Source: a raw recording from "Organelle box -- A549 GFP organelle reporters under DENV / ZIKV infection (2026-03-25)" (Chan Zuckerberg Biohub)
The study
Live human A549 lung adenocarcinoma cells, each well carrying one GFP-tagged organelle marker, were imaged in 3D every 6 h on a spinning-disk confocal in two uninfected wells, a Dengue well and a Zika well. The collection lets organelle markers be compared across these conditions.

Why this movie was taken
It is one field of the Zika-infected well D5 (9 fields filmed with this marker; fields may overlap and are not independent replicates). It was not chosen for what it shows and may be uneventful. Left panel: GFP-tagged G3BP1, a marker for stress granules, as the archive's maximum projection, which may not span the full cell depth; gamma 0.7, fixed contrast, brightest parts can saturate. Right panel: label-free phase of the same field, one plane, reconstructed from brightfield. No channel reports which cells are infected, and virus dose is not given. Scale 0.353 µm per pixel. Only 4 frames, at 0, 6, 12 and 18 h after the first; filming began a few hours after virus was added, exact delay not stated. Cells can move, divide or detach unseen between frames. No correction for bleaching, drift or focus was added.

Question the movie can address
Does the distribution or brightness of G3BP1-GFP, or the cells' number and shape, change over 18 h in a Zika-exposed well, and in which cells?

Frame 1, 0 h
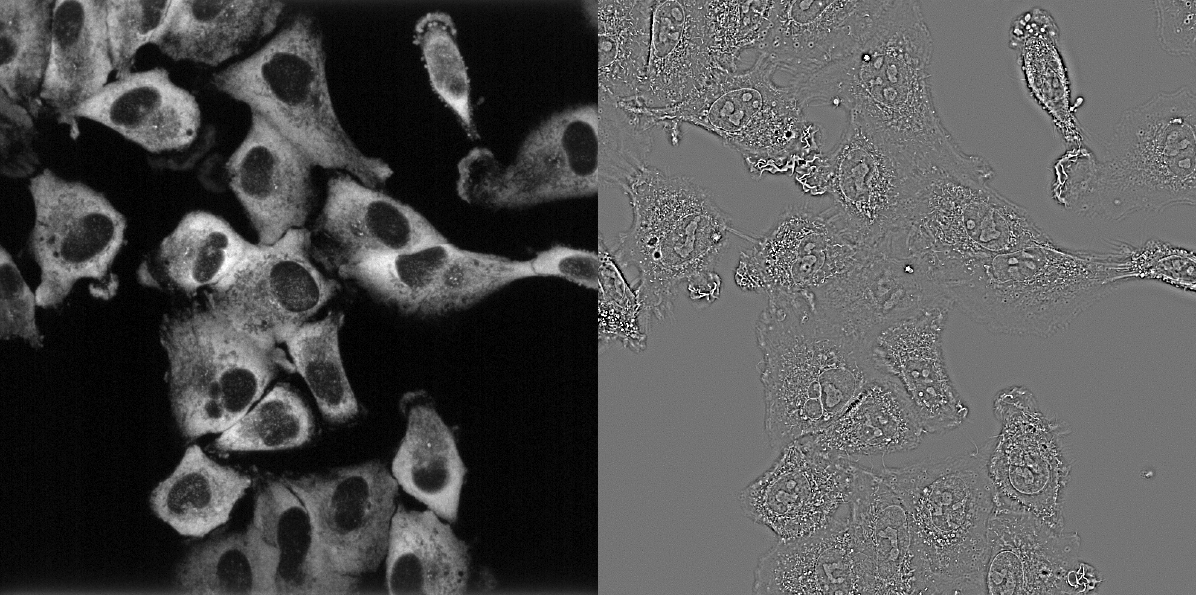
These A549 lung epithelial cells carry GFP-tagged G3BP1, a cytoplasmic RNA-binding protein that works as a switch. While ribosomes occupy mRNAs, G3BP1 stays dispersed. When stress kinases such as PKR phosphorylate eIF2α and initiation stalls, mRNAs shed their ribosomes, and G3BP1 binds the exposed RNA and condenses with it into stress granules, usually within an hour. Zika puts this switch under opposing pressures: its double-stranded RNA, made in remodelled ER, can activate PKR, yet in other work the virus suppresses granule assembly, and its capsid binds G3BP1 (PMC6613768). Granules can also come and go between 6 h samples.

At this first time point, a few hours after virus was added, the switch looks off in nearly every cell. G3BP1 fills the cytoplasm and is largely excluded from nuclei, with no crowd of large granules. A few cells hold tiny bright specks near the nucleus, which could be small condensates or other GFP accumulations; uninfected cells carry similar specks, so they are not a stress response. Dark round holes beside some nuclei exclude G3BP1 as strongly as the nucleus does. They are probably nuclear lobes or micronuclei, which are common in uninfected A549 cells too, though a vacuole remains possible. Brightness differs between cells, likely through expression level and thickness. Most cells are flat and well attached, though one isolated, narrow cell has a blebbed end. Which cells are infected is unknown.

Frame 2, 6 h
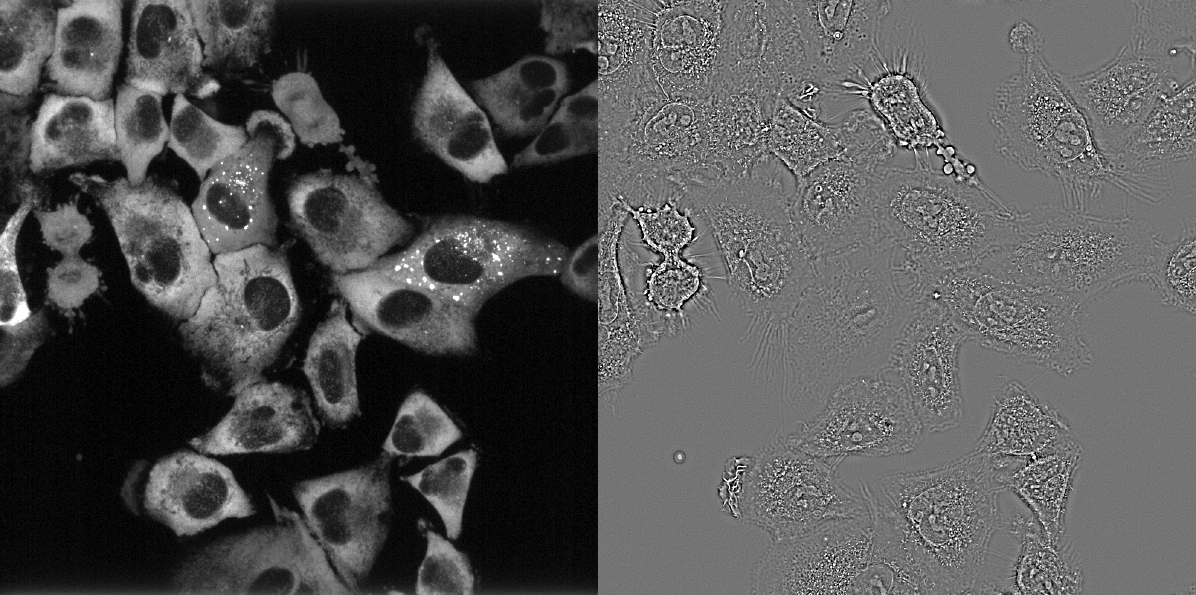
Two of about thirty cells have flipped the G3BP1 switch. In each, much of the protein has gathered into dozens of bright, compact cytoplasmic foci about 1 µm across, a few larger, while touching neighbours stay diffuse. They could be stress granules, but in other work double-stranded RNA drives A549 cells to activate RNase L and form small G3BP1 bodies instead (PMC7008361), which this marker cannot tell apart. Between its foci, the upper cell's cytoplasm is dimmer than most touching neighbours', which fits G3BP1 being drawn into condensates, although thinness or low expression would look the same. Overexpression is an unlikely cause, because the brightest cell in the field, a narrow one, holds no foci. A well-wide stress should hit most cells, and cells in uninfected fields hold no such crowd of foci at this time. The trigger is therefore probably internal: viral RNA sensed where infection is advanced is a good candidate, but no marker shows infection, and other stresses remain possible.

Most of the population still looks healthy. One cell is in anaphase and another is pinching in two; both are rounded, with retraction fibres. G3BP1 fills them without foci; with the interphase nucleus dismantled, only the chromatin remains as dark patches. The narrow, blebbed cell has probably respread into the flat one now in its place, so its earlier shape need not have meant dying.

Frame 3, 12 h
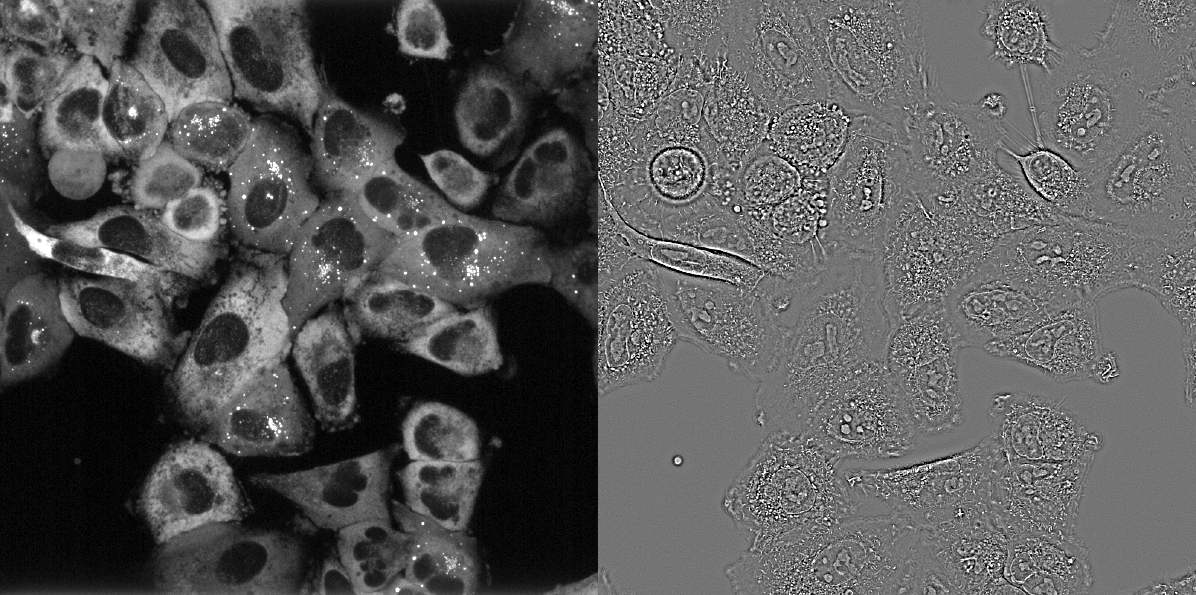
G3BP1 condensation has spread from two cells to roughly a dozen of about forty, many forming a contiguous patch, while diffuse cells still lie directly beside them. Cells in uninfected fields remain diffuse at the same time, which argues against handling, imaging or culture age as the cause. The mosaic fits infected cells reaching a double-stranded RNA threshold at different times, perhaps helped by interferon priming or local spread, but infection remains unmarked.

The two earlier responders probably still hold foci, although six hours is long enough for granules to dissolve and re-form unseen. Most positive cells have a smooth, rather dim cytoplasm, as if G3BP1 were drawn into condensates. Many of their foci cluster beside the nucleus, with others scattered outward, and their typical size, about 1 µm, has not changed. Cells therefore gain condensates mainly by switching on one after another, not by growing larger ones. Stress granules and RNase L bodies both remain possible.

The narrow, very bright cell still holds no foci, so a high G3BP1 level alone does not condense it. Most positive cells remain spread, so condensation is not causing immediate detachment. One smooth, rounded cell without foci is probably in mitosis.

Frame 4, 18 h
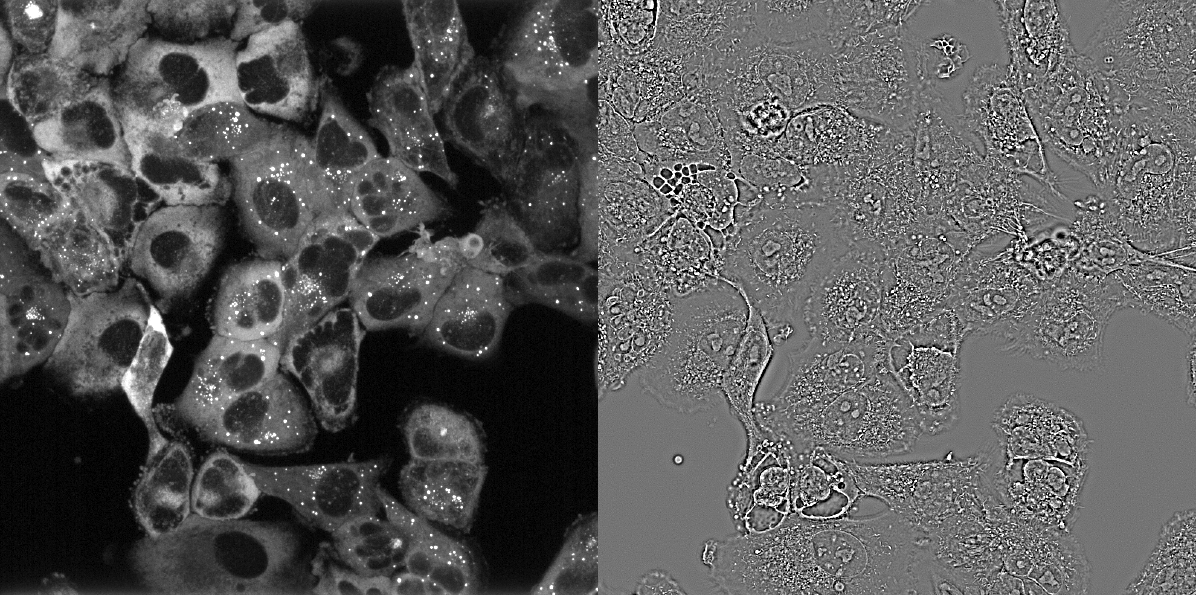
G3BP1 condensation has become the majority state, in roughly 25 of about 47 cells, while uninfected fields are still diffuse. New responders include one of a touching pair near the lower edge, diffuse at 12 h and now full of bright foci. Some responders identifiable at 12 h still carry foci, so condensation is either sustained or recurrent. Positive cells are on average dimmer between foci than diffuse ones, as sequestration predicts, but several keep a fairly bright diffuse pool, so the drain is partial and expression or thickness also contributes.

A second phenotype has appeared. A few cells are packed with large G3BP1-free vacuoles, plain in phase, yet mostly lack bright foci. One can be followed back clearly, and another probably: both were diffuse, without a crowd of foci, at 6 and 12 h, so they need not have passed through a lasting condensed state. In other cells, Zika swells the ER into massive vacuoles (PMC6971992), so these may be infected cells in which virus restrains condensation; other stress could also swell compartments. Some nuclei bend around a cytoplasmic mass, but lobed and kidney-shaped nuclei are common in uninfected cells, so this is weak evidence for a replication compartment.

Two granular, collapsed bodies suggest some death, but most foci-bearing cells remain spread. The contrast with uninfected wells ties condensation to the virus-exposed well, yet without an infection marker neither state can be assigned to infected cells.

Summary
G3BP1 works as a switch: dispersed while ribosomes occupy mRNA, condensed into granules when translation initiation stalls and exposes RNA. Zika can push it both ways, since its double-stranded RNA can activate PKR or RNase L while, in other work, the virus suppresses granule assembly (PMC6613768). At 0 h nearly every A549 cell held G3BP1 diffuse in the cytoplasm, with only rare specks. By 6 h two cells had gathered it into dozens of foci while touching neighbours stayed diffuse and others divided. By 12 h roughly a dozen of about forty cells were positive, many in one patch, and by 18 h roughly 25 of about 47. Uninfected fields stayed diffuse throughout. This staggered, cell-by-cell spread suggests an internal trigger, probably viral RNA reaching a threshold, although cells could also differ in sensitivity to signals from infected neighbours. At 18 h a few cells were packed with large vacuoles and mostly lacked bright foci. Two collapsed bodies suggested limited death. Continuous granules cannot be distinguished from granules that dissolved and re-formed between samples.

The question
The movie answers partly. G3BP1 distribution clearly changes: diffuse at 0 h, condensed in two cells at 6 h, about a dozen at 12 h and about half or slightly more at 18 h. One field from each of two uninfected wells shows no such change, a second field of the Zika well repeats it, and a dengue field shows only a few positive cells. Condensation is therefore linked to this Zika-exposed well, though it is a single well. Brightness is less informative: at 18 h positive cells are on average dimmer between foci than diffuse ones, but some keep a bright diffuse pool, and expression, thickness and bleaching can contribute. Cells cover about 47% of the field at 0 h and 72% at 18 h, a rise also seen in uninfected fields, consistent with division and migration; there is no mass detachment. Most positive cells stay spread, while vacuolated cells appear at 18 h. Which responders are infected cannot be told without an infection marker.

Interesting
First, the nature of the foci is open. They stay near 1 µm across from 6 to 18 h, clustered near the nucleus and scattered, while the number of positive cells rises, so the movie shows no clear shift in type. In other work, A549 cells with RNase L answer double-stranded RNA with small, round RNase L-dependent bodies, and form stress granules when RNase L is removed (PMC7008361); even then only about 10% of Zika-infected cells held stress granules at 24 h (PMC10830107). RNase L bodies are thus a serious alternative here, but size alone cannot decide. Knocking out PKR or RNase L, staining poly(A)-binding protein and adding emetine, which leaves RNase L bodies intact (PMC7008361), would separate them.

Second, the heavily vacuolated cells at 18 h mostly lack bright foci. One of them clearly, and another probably, was also diffuse at 6 and 12 h, which argues against a long-lasting granule stage but not against a brief one. Virus may restrain condensation in these cells, or vacuolation may be a separate stress. No such cells were seen in the uninfected fields. The appearance is clear, the link uncertain. Staining for viral envelope, double-stranded RNA and ER, with imaging every few minutes, would test it.

Third, some nuclei bend around a cytoplasmic mass at 18 h. Lobed and kidney-shaped nuclei are common in uninfected wells, so this is probably mostly A549 nuclear shape, and a replication compartment is only a guess. NS3 and double-stranded RNA staining would test it.

